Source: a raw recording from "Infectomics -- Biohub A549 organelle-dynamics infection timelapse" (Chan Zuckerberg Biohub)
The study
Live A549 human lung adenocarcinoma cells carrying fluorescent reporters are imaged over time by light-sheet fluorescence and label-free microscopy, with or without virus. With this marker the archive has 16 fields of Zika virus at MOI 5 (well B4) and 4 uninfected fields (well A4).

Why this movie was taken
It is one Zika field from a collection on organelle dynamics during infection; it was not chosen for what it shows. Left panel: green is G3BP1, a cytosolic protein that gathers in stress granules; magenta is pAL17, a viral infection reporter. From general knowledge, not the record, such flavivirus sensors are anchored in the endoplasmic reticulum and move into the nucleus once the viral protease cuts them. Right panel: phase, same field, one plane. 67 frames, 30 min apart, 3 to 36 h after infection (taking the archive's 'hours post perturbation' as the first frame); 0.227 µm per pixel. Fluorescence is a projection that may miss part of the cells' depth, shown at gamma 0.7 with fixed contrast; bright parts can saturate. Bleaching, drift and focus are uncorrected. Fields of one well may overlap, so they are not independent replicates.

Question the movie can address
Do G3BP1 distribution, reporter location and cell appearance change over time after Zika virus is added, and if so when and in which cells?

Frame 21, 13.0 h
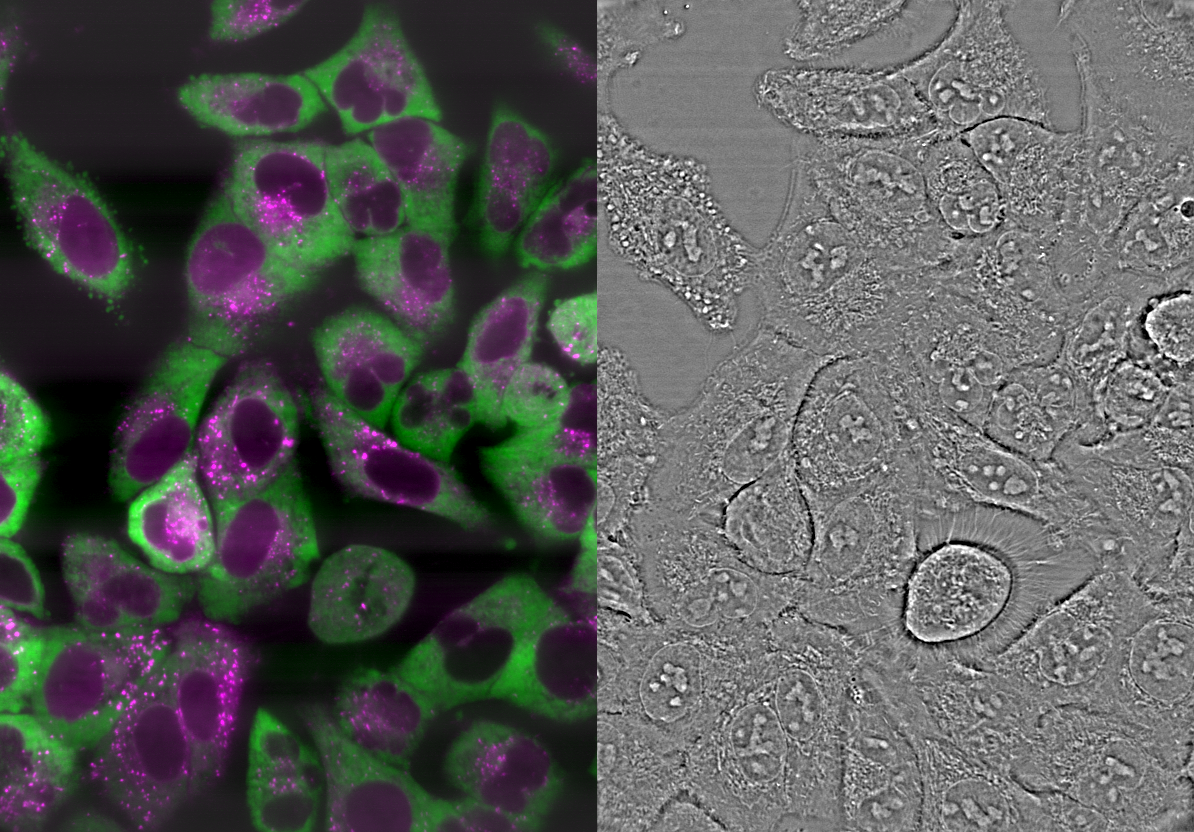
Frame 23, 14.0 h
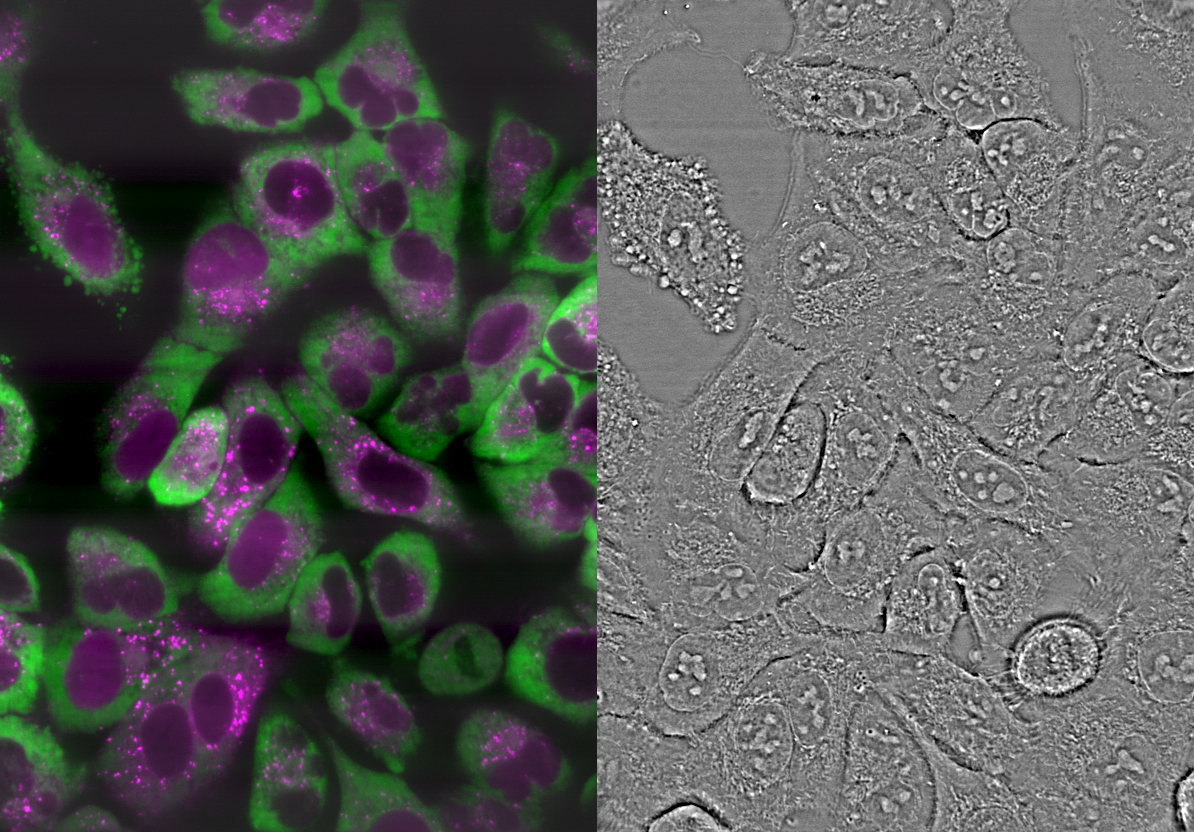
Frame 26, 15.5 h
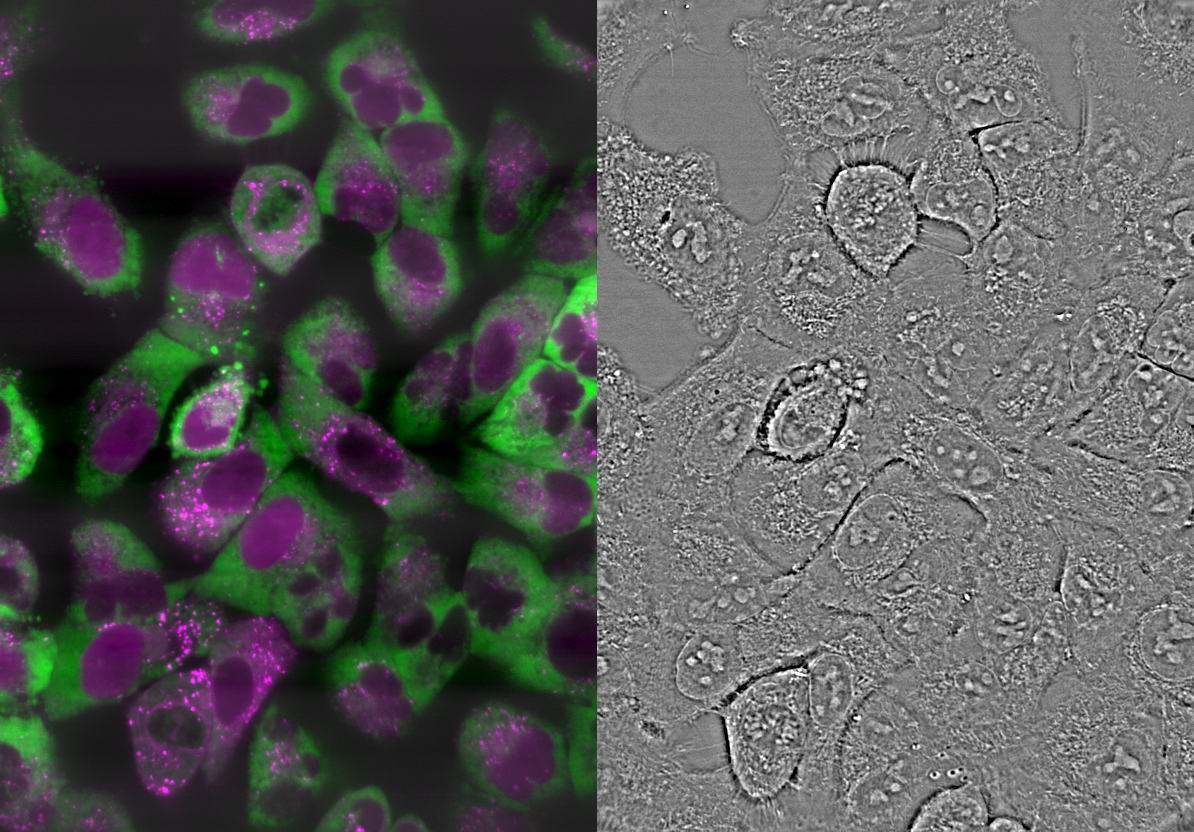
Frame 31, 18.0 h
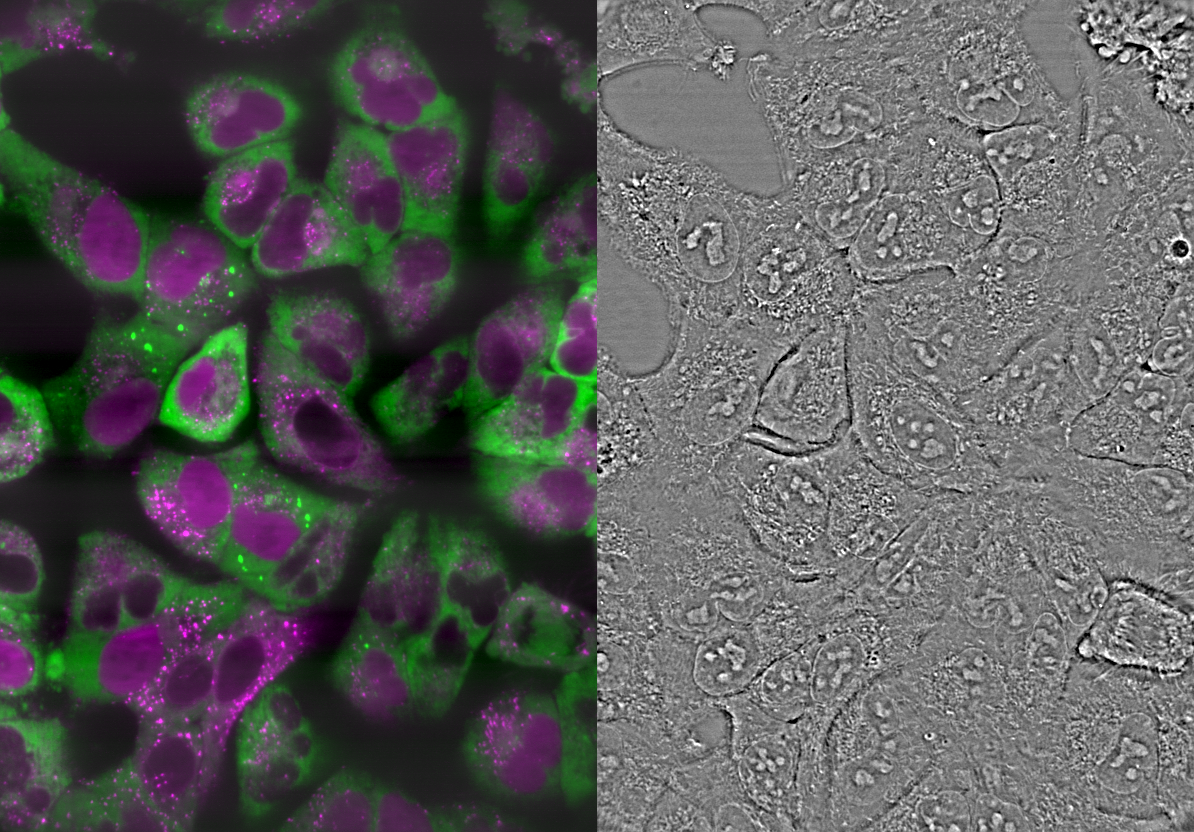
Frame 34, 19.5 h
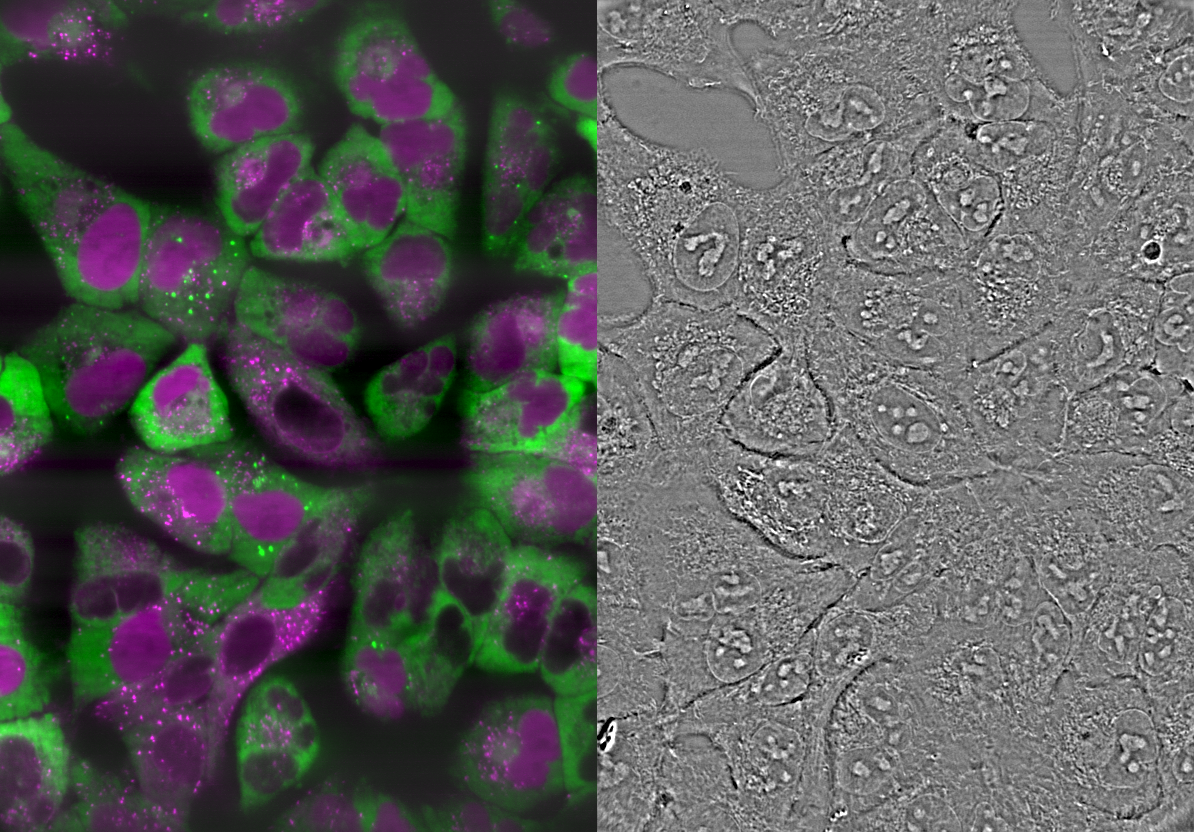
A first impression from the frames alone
Granules may follow nuclear reporter by a similar lag of a few hours, whatever the clock time of conversion. Seen: the early converters gain nuclear pAL17 at 13–14 h and granules at about 15.5–16 h. The flat cell gains nuclear reporter around 26–28 h and granules by about 30 h. The mid-field spindle cell, granule-free for most of the movie, converts at 28–31.5 h, shows a few specks by about 31.5–32 h and many small granules by 35 h. Inference: granule assembly may be timed from each cell's own viral onset, not from time in culture, as expected if replication products build up to a PKR threshold. The late granule burst in the spindle cell is not in the notes, and it turns the former granule-free comparison cell into a within-cell test.

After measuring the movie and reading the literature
Granules follow viral reporter, with uneven delays
In one filmed field of living cells given Zika virus, specks of the protein G3BP1 appeared at or after the first rise of a viral-protease reporter in the nucleus in all 16 cells that could be timed, but the delay ran from nothing to 16 hours and some cells with the reporter never made specks.

The main limit first: the short, similar delay seen in this field was not found in either other Zika field opened, and no test of cause was possible.

The reader saw cells gain G3BP1 granules a few hours after the viral-protease reporter entered their nucleus, and proposed a delay timed from each cell's own infection. The description holds for 4 of 4 named cells. The early pair reach reporter half-rise at 13.5 and 14.5 h and have granules at 15.5 and 16.5 h; the flat cell, 28 and about 29.5 h. The spindle cell is the best case: dark-nucleated and almost granule-free, its nucleus brightens from about 26 h, and its count goes from 0-1 before 31.5 h to 16-22 by 34.5-36 h.

I tracked 19 cells. In 16 of 16 scorable cells granules came with or after the first (25%) reporter rise; with half-rise, 3 of 16 had granules earlier. Onset follows conversion (rho about 0.75) and lags scatter less than in shuffled pairs (SD 4.25 against 6.8 h), but a nuclear/cytoplasmic ratio gives only rho 0.53, and 0.49 without the spindle cell.

"Similar" is too strong. Lags are within 6 h in 12 of 16 cells and 9-16 h in four; a converted cell had none by 33 h. In the other Zika fields, 1 of 8 converters by eye (0 by counter) and 0 of 4 by counter made granules within 6 h of half-rise. Counting only cells that form granules makes the rule look tighter. Uninfected fields show no granule wave, though they were viewed sparsely and one was counted.

Projection could hide granules or assign a neighbour's, shifting individual onsets; it is unlikely to create the spindle cell's sequence.

The best reading is a conditional, variably delayed result of replication in the same cell. That is inference. Bulk work in Zika-infected A549 places PKR-dependent eIF2alpha phosphorylation after 12 h, peaking at 24 h (PMC10653888), near the 23 h median onset here. But A549 also make small round G3BP1 bodies that need RNase L, not PKR (PMC7008361). Neither was tested, so a PKR threshold is not shown.

No paper comes with the record. Granules in a minority of infected cells, late eIF2alpha phosphorylation and live protease reporters are known; only the per-cell delay distribution seems unprinted. It needs all 16 fields, independent wells, blind scoring and survival analysis.

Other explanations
1) RNase L-dependent bodies, not PKR stress granules: about 40%. For: A549 make small round G3BP1 bodies, PKR-independent, after dsRNA (PMC7008361). Against: PMC10830107 reports granules called SGs in 10% of Zika-infected A549, nearly all p-eIF2alpha positive, and larger granules occur here. Not testable here.
2) Common clock (culture age, light, secreted interferon): about 12%. For: field spot totals rise steadily (34 to 278 after 7 h; other Zika fields also rise) and the ratio-based correlation is modest. Against: shuffled pairings fit worse; one uninfected field stays at 40-87, itself with a slight late rise.
3) Selection: about 30% for a material effect on the correlation. Cells that never granulate have no lag and drop out; tracked cells were hand-picked, with sisters and neighbours included.
4) Reporter kinetics and threshold choice: about 35% as a contributor. K is +2 or -2.5 h, and J2 +5.25 or -1.75 h, depending on threshold.
5) Projection, overlap, focus: <5% for the existence of the order in F; perhaps 20% for some individual late or missing onsets. The projection may miss depth and hide granules, or give a neighbour's granules to a cell (C). Edge blebs fooled the counter in D (10 h) and probably edges in L (20 h), so eye-scored onset was used.

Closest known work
Nearest: PMC10653888 (opened at passages). Same cells and virus, p-eIF2alpha after 12 h, peaking at 24 h, PKR-dependent; fixed bulk and flow data, no per-cell lag in the passages read. Left as new: only the per-cell delay distribution between protease reporter and G3BP1 granules, in one field.
PMC10830107 (opened at passages): 10% of Zika-infected A549 with granules at 24 h; fixed.
PMC7008361 (opened at passages): live RNase L bodies after synthetic dsRNA; no Zika in passages read.
PMC5850402 (opened at passages): Zika protease reporter in living A549, per-cell time from nuclear entry to death; no G3BP1 in passages read.
PMC6613768 (opened at passages): Zika in Huh7, about 10% of infected cells with granules at 24 h; fixed.
Abstracts only: PMC5531678, Zika inhibits granule assembly under oxidative stress; PMC13387004, HCV, G3BP1 reaches lipid droplets several hours or more after Core; PMC9640912, live dengue protease/ER reporter.

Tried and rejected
Automatic nucleus segmentation (8): gaps between cells were called nuclei; replaced by hand keypoints with local refinement. First measuring run gave no output (17). G3BP1 level does not predict lag (rho -0.13, p 0.63); peak nuclear reporter rho 0.49, p 0.056, not claimed. Lag does not shrink with later conversion (early 2.5-9 h, late 0-16 h) (37). Field spot totals include edge errors and cannot test per-cell timing. By eye, one cell in an uninfected field had bright cytoplasm and a lit nucleus (14), and another uninfected field had a perinuclear green patch late (28): neither marker is perfectly specific. The control fields were not tracked cell by cell. In other3, cell f was already converted when tracking began and is not counted.

